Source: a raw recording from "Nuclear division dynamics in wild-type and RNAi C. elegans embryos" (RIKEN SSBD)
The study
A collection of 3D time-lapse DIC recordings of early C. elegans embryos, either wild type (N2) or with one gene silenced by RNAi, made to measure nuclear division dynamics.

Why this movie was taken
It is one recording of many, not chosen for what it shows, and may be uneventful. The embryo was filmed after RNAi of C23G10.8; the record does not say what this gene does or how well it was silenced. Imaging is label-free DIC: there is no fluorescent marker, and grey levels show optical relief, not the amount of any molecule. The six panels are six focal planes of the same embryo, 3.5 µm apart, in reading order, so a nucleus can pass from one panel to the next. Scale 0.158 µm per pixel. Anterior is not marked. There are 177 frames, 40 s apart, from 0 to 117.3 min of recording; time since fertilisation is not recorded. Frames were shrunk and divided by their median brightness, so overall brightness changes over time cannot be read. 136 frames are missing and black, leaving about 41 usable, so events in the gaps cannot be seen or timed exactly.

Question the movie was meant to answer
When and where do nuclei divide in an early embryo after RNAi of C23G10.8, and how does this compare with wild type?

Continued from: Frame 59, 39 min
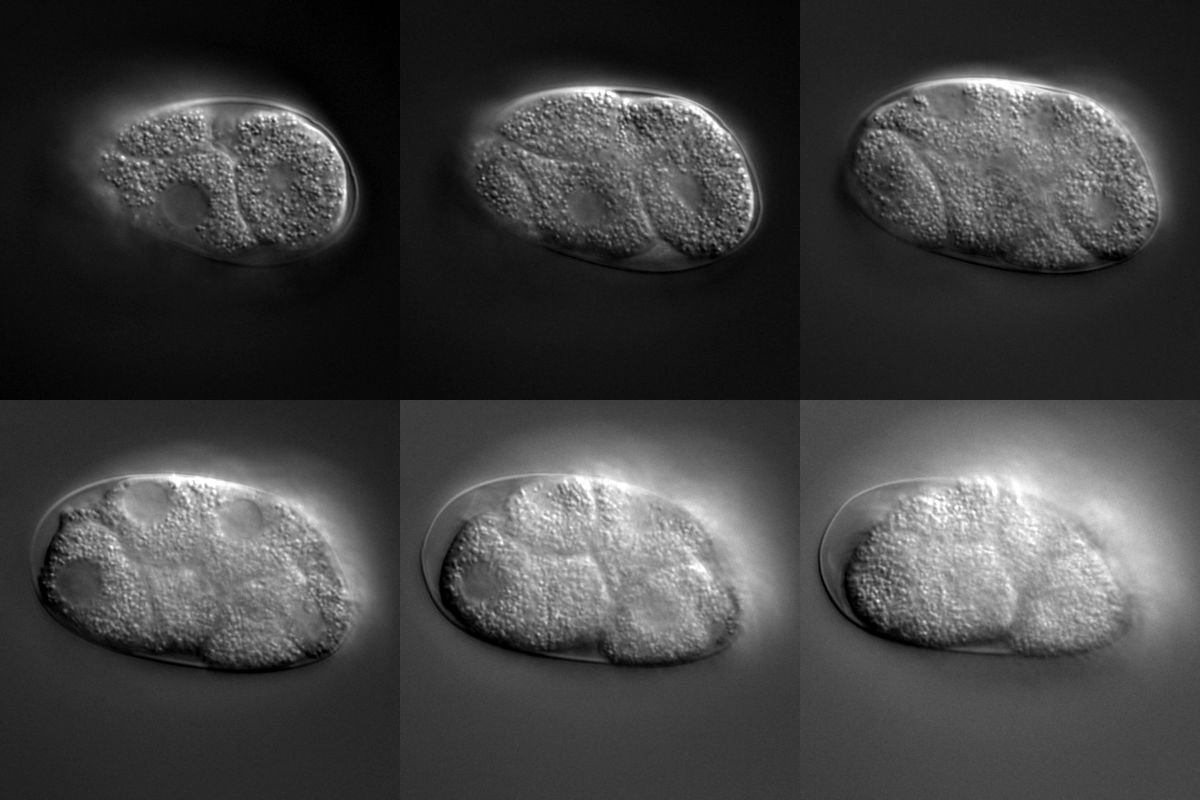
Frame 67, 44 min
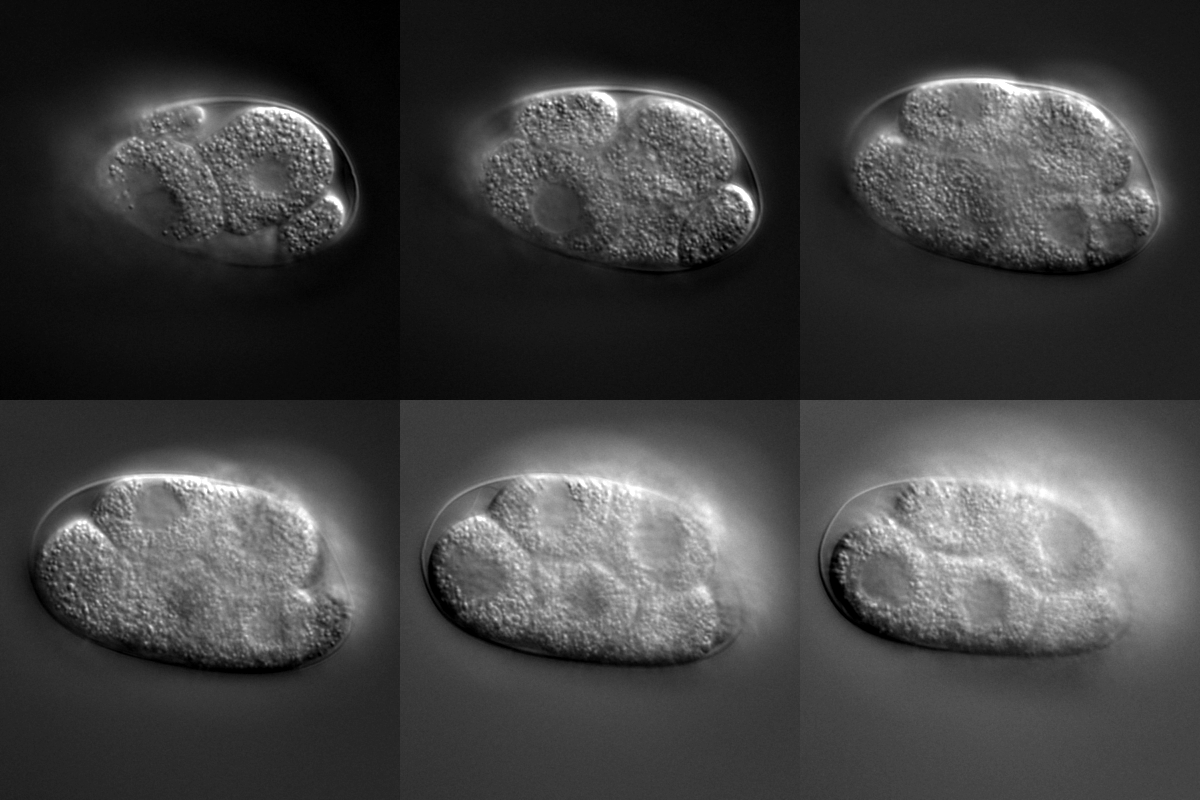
P2 has divided unequally, bringing the embryo to the eight-cell stage. A small, granule-rich cell at the posterior end, probably P3, is now set off by a curved membrane and a surface cleft from a much larger sister, probably C, whose clear nuclear area lies in the shallowest plane. This supports the earlier reading that P2 was in mitosis. In wild type, PAR polarity makes this division asymmetric and places P3 on the ventral side, against E; the small cell's position beside the presumed E fits.

MS and E have completed mitotic exit: MS now has a distinct round nucleus in the deep planes, and E's nuclear area lies next to P3. The AB granddaughters are in late interphase or perhaps prophase, with large nuclei and no furrows, about 12 minutes after their parents cleaved. The anterior AB cell has spread into the fluid-filled space, probably as the cortex relaxed and neighbours pushed it forward. Division order still looks normal.

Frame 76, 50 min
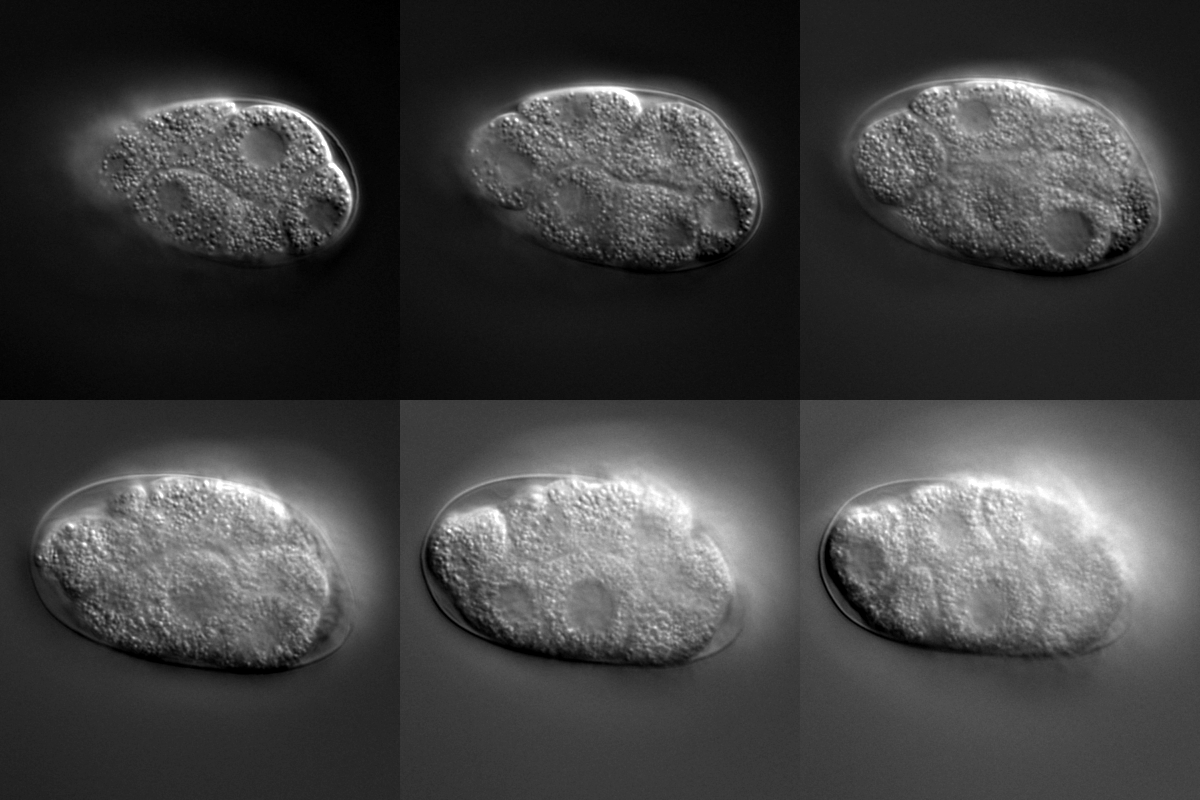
The AB granddaughters have gone through mitosis and divided, probably taking the embryo to the 12-cell stage: eight AB cells plus MS, E, C and P3. At 45 min the shallow anterior AB cell had already exchanged its round nucleus for an elongated clear zone, supporting the earlier suspicion of prophase. By 50 min a curved membrane runs between two smaller clear areas there, and the deep anterior cell has likewise given way to smaller nuclei. I cannot trace all eight AB cells, so the count and their synchrony are inferred. Roughly 13–18 minutes since their parents cleaved shows no clear delay.

MS, E, C and P3 have not divided. Each has a distinct nucleus, especially large and crisp in MS and E, probably through continued import during interphase. Their later timing matches wild type, where these lineages cycle more slowly than AB.

P3 has flattened against C and E and its cleft has largely closed, again probably reflecting adhesion and cortical relaxation after cytokinesis.

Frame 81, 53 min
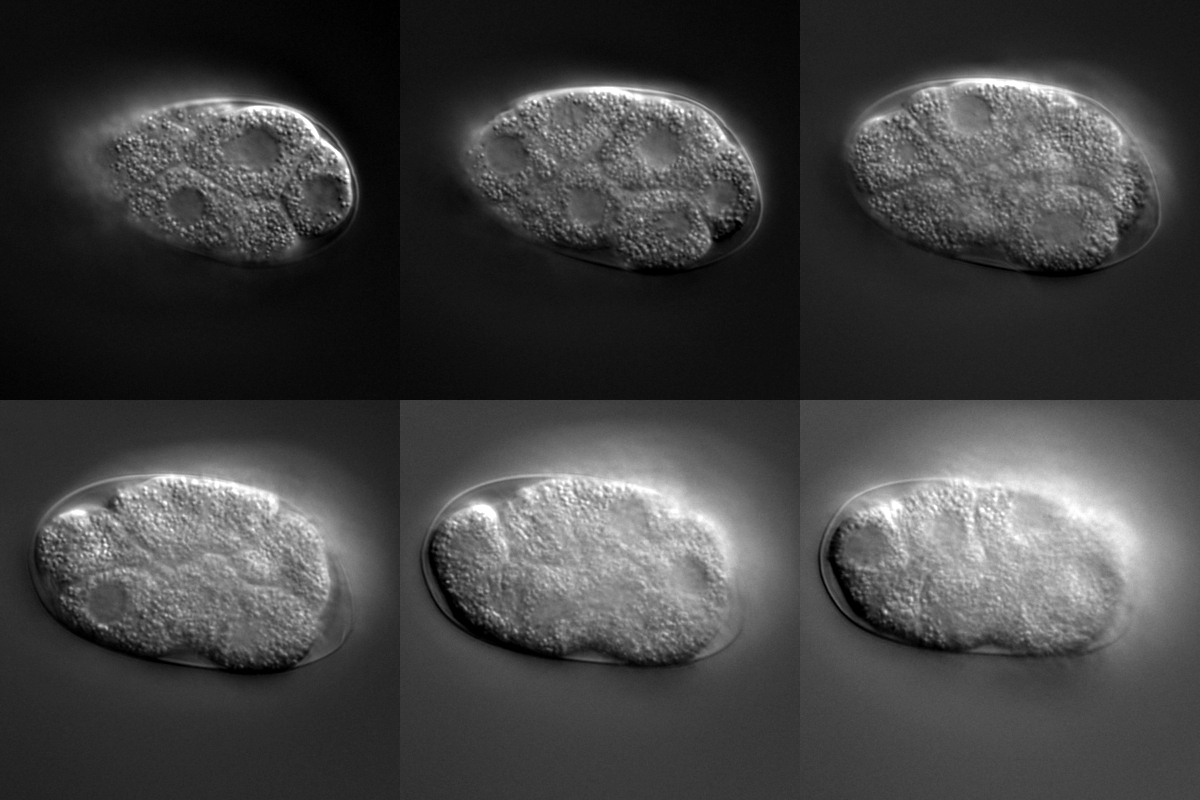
MS has entered mitosis, with E probably close behind, so the endomesoderm lineages are now taking their turn after the AB round. MS's large, crisp nucleus was plain in the deep planes at 50 min; by 52 min it had faded to a vague clear area, and now no outline remains, so its envelope has probably broken down. E still has a large clear area, but its edge is blurred and E bulges ventrally, suggesting prophase and the cortical stiffening of mitotic rounding. A new ventral notch in the deeper planes could be the MS–E boundary sharpening as these cells round, or MS's first furrow; no complete membrane settles this. In wild type, MS also slightly precedes E.

The AB daughters show small, round nuclei in several planes, supporting their earlier division. C's nucleus has broadened and become less crisp, perhaps in late interphase or prophase, while P3 keeps a distinct nucleus, consistent with the germline's slow cycle. No timing defect is evident.

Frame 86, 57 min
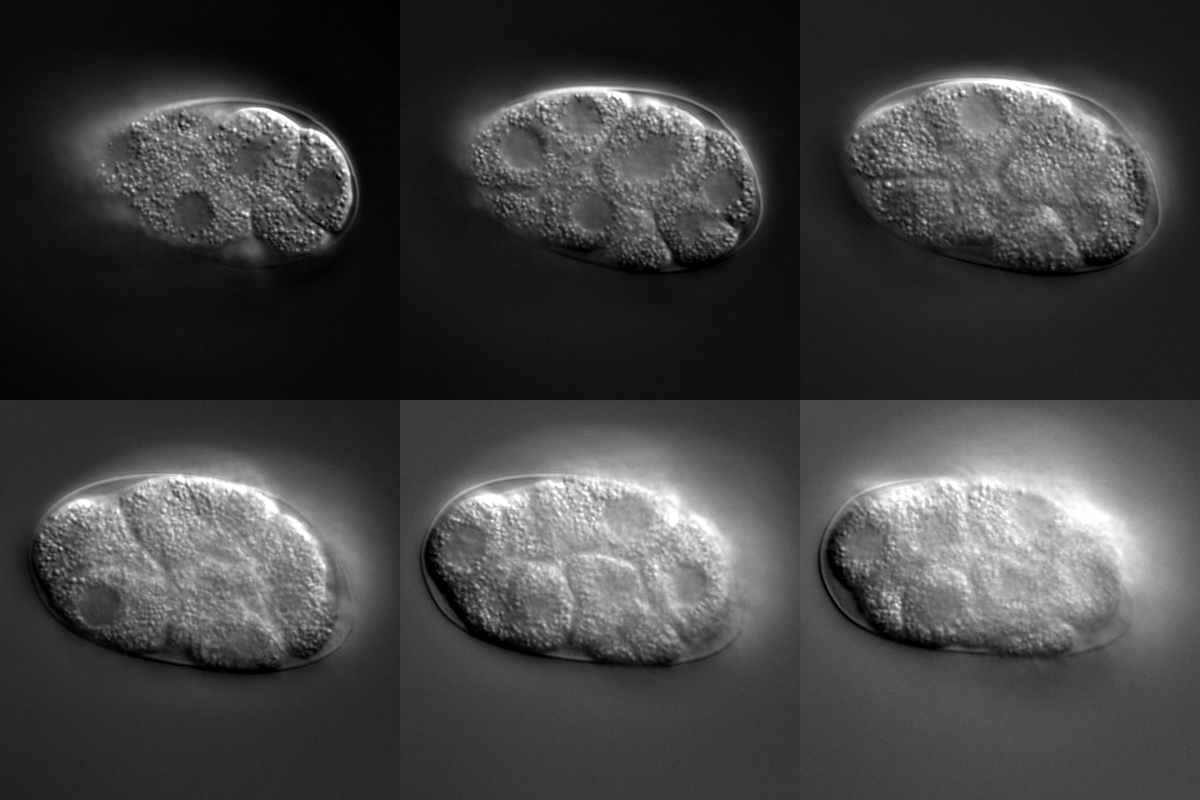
E has divided and MS probably has too, which would take the embryo to about 14 cells: eight AB, two MS, two E, C and P3. In the shallow planes, E's single nucleus and ventral bulge have been replaced by two cells separated by a new membrane that reaches the ventral surface. They are arranged roughly anterior to posterior, as Ea and Ep are in wild type. The posterior one shows an indistinct nuclear area, suggesting recent mitotic exit. Deeper, rounded neighbours with sharp boundaries and re-forming nuclei occupy the former MS region; they are probably MS daughters, although one profile could include Ea. This supports the earlier mitotic readings for both cells.

C has now probably entered mitosis. It has rounded against its neighbours, and its nucleus has become a broad, diffuse clear zone, but it has no furrow. P3 keeps a distinct nucleus, while the AB nuclei have grown large and round in interphase. The wild-type order of MS/E, then C, then P3 still holds, although the gap hides whether MS preceded E.

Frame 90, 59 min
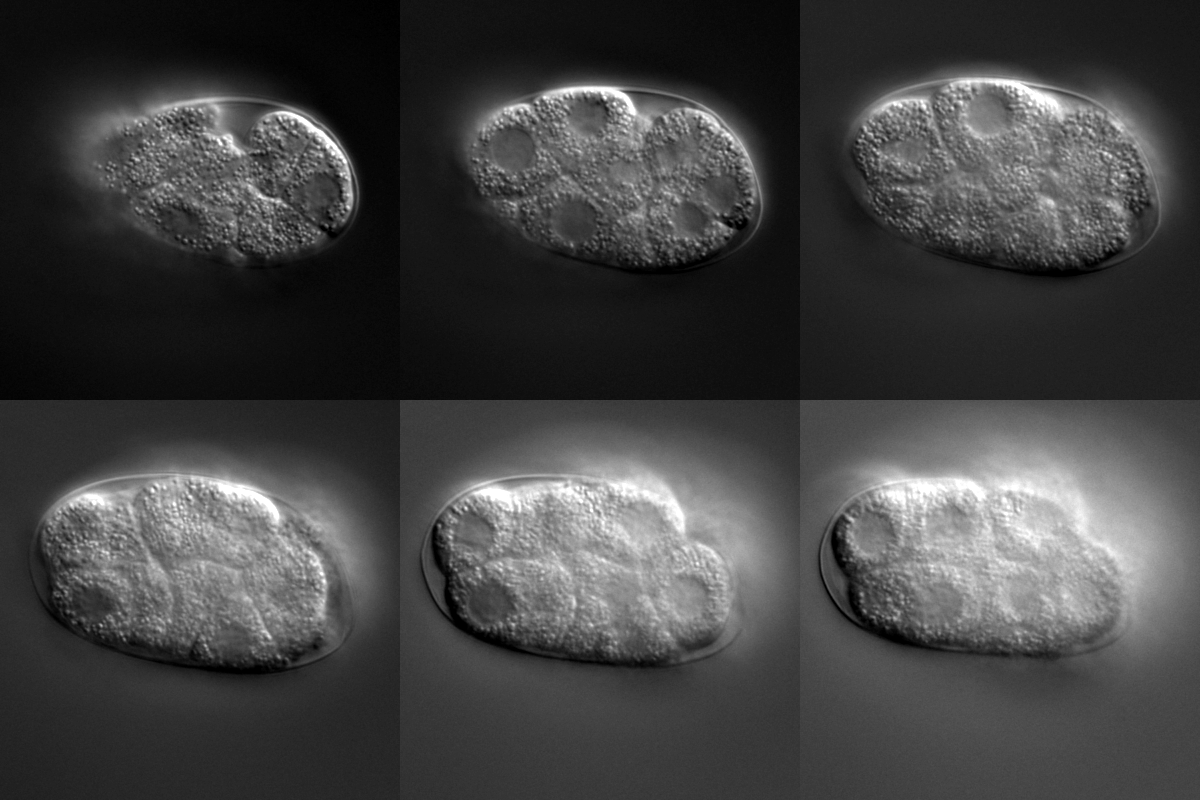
C has gone from mitosis into cleavage, probably bringing the embryo to about 15 cells. Its broad, diffuse clear zone is now two smaller ones, one near the embryo's middle and one toward the posterior. A deep dorsal notch separates the lobes around them in the shallow planes, probably cut by an actomyosin ring. The daughters, presumably Ca and Cp, lie roughly anterior to posterior, as in wild type, although I cannot follow a complete membrane between them. This supports the earlier mitotic reading; C divided about 15–20 minutes after P2 did.

The presumed Ep has rebuilt a distinct round nucleus, and the ventral cleft beside the E daughters has largely closed, probably as their cortex relaxed and adhesion spread their contacts. P3 keeps its nucleus, so C still precedes the germline cell. The AB cells retain large, round nuclei, consistent with late interphase. No timing or orientation defect is evident.

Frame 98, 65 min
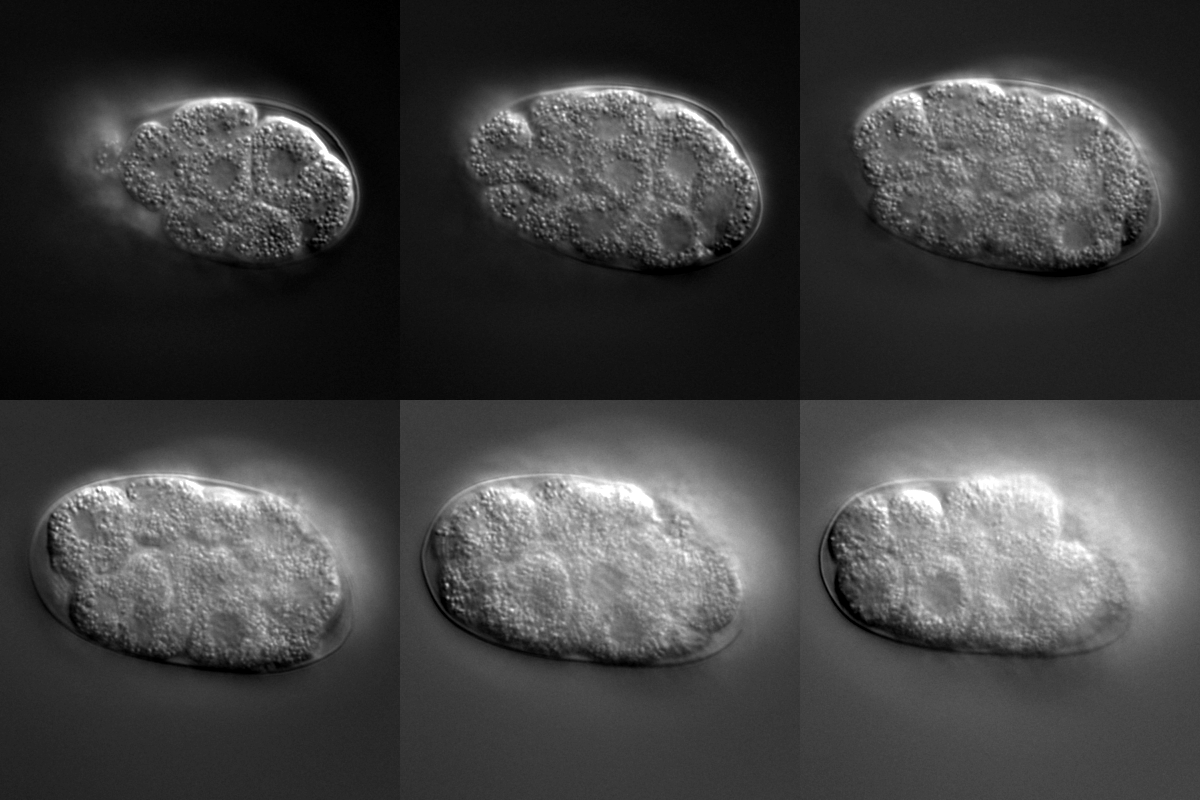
The AB lineage has passed through another nearly synchronous mitosis, probably reaching or approaching 16 AB cells. At 61 min its nuclei were still large and round, and by 62 min some had blurred. Now the single nuclei are gone from the shallow anterior, dorsal and shallow ventral cells, replaced by smaller or vague clear areas, with new clefts between lobes anteriorly and dorsally. Some cells may still be finishing cytokinesis, and I cannot trace every daughter. This round follows the last by about 15–18 minutes, close to wild type.

Ca and Cp have completed separation: C's notch deepened into a continuous membrane by 62 min, and each has rebuilt a round nucleus, confirming the earlier reading of cleavage.

P3's large nucleus has disappeared from the shallowest plane, leaving an elongated, diffuse clear zone just beneath. P3 is probably in mitosis, since no furrow is visible, though nuclear movement could contribute. Its timing after C preserves the wild-type order. Ep and some deep ventral cells still have interphase-like nuclei, as expected if E and MS descendants cycle more slowly.

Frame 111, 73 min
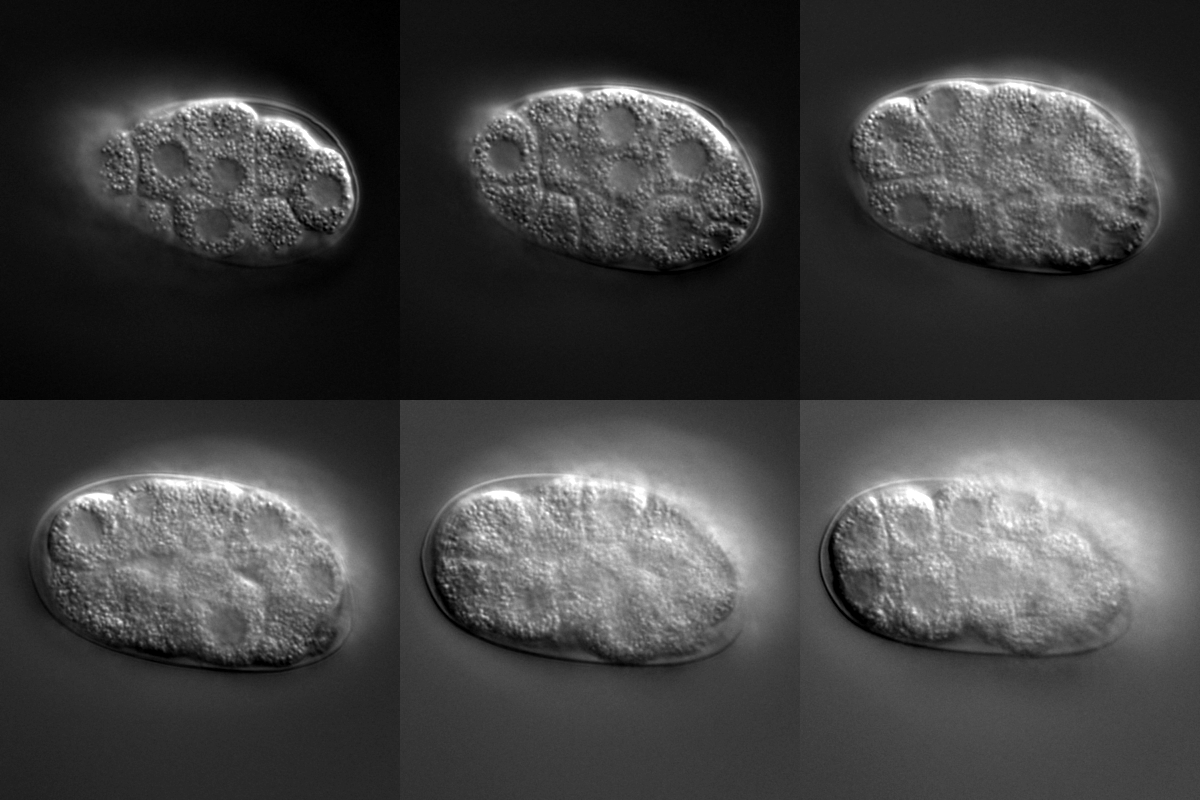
P3 has probably divided, and the AB cells have finished mitosis, bringing the embryo to about 24 cells by lineage inference. By 71 min, P3's diffuse clear zone had given way to a small posterior cell with a rebuilt round nucleus and a sharp curved membrane. This is probably D or P4; a small cleft beside Ep may mark its sister, whose nucleus I cannot follow.

AB cells now have large, round interphase nuclei. A close pair in the anterior ventral region probably belongs to sisters, although no clear membrane separates them in that plane.

The MS daughters have probably entered mitosis: crisp deep ventral nuclei at 71 min have become broad, diffuse zones by 73 min. About 16 minutes since MS divided is plausible for wild type. Ep and its presumed sister keep distinct nuclei, fitting E's lengthened cycle, which in wild type accompanies gastrulation. A deep ventral notch could reflect MS rounding or cleavage, or early ingression; no E cell has visibly moved inward. No division defect is evident.

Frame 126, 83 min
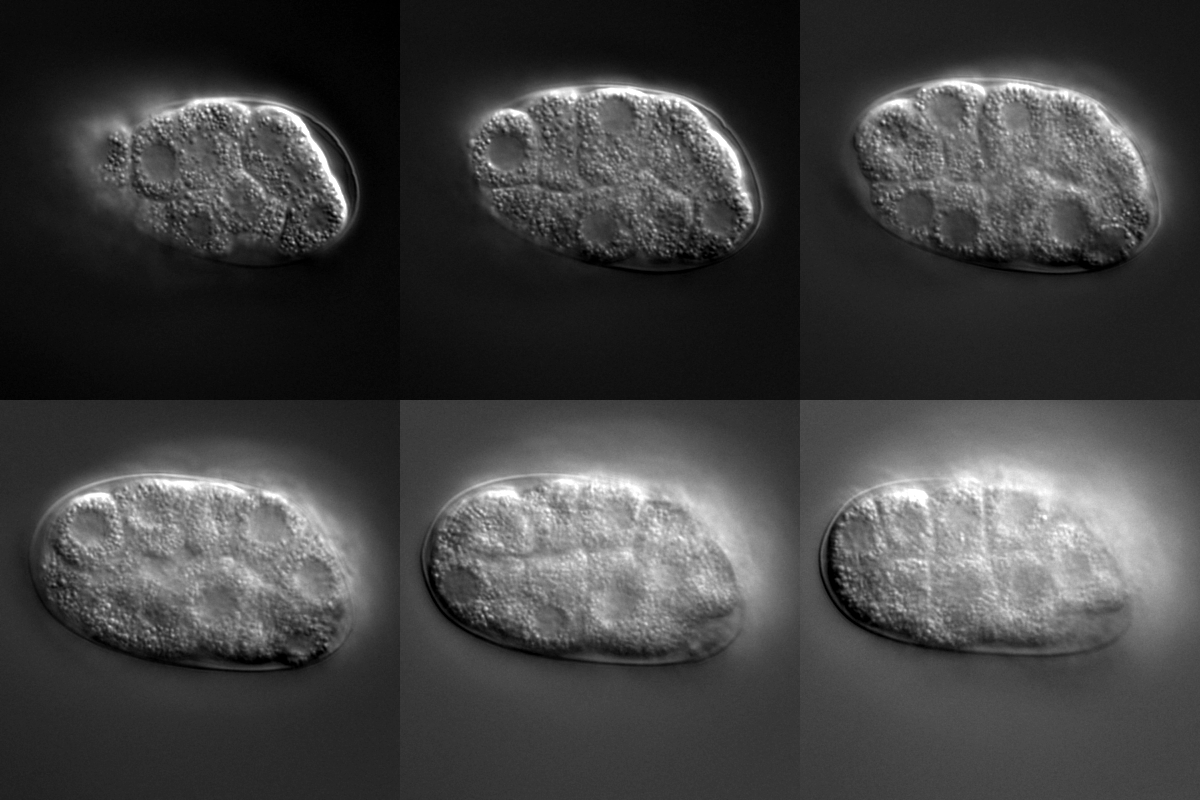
The two C daughters are now dividing. At 81 min both still had large, round nuclei in the shallow dorsal planes; by 83 min both nuclei are gone. The posterior cell, probably Cp, is stretched along the embryo with two pale zones and no furrow, as in anaphase. Two pale zones, one in a newly rounded cell, replace the anterior nucleus, so Ca is probably slightly ahead. This comes about 24 minutes after C cleaved.

The AB cells keep large, round nuclei, including the anterior dorsal cell and the close ventral pair, about 18 minutes after their last mitosis. In wild type, this cycle is also longer than earlier ones, so it suggests no arrest. The MS daughters have probably divided: rounded cells flanked the deep ventral notch at 76 min, then the notch closed and discrete nuclei replaced their diffuse zones.

A presumed E nucleus in a middle plane has moved about 4–5 µm inward from the ventral surface since 76 min. This is probably early gastrulation, which in wild type begins at the 26-cell stage as Ea and Ep internalise (PMC3583717), and 26 is the count inferred here before the C daughters divide. Nuclear migration could contribute. P4 and D cannot be assigned securely.

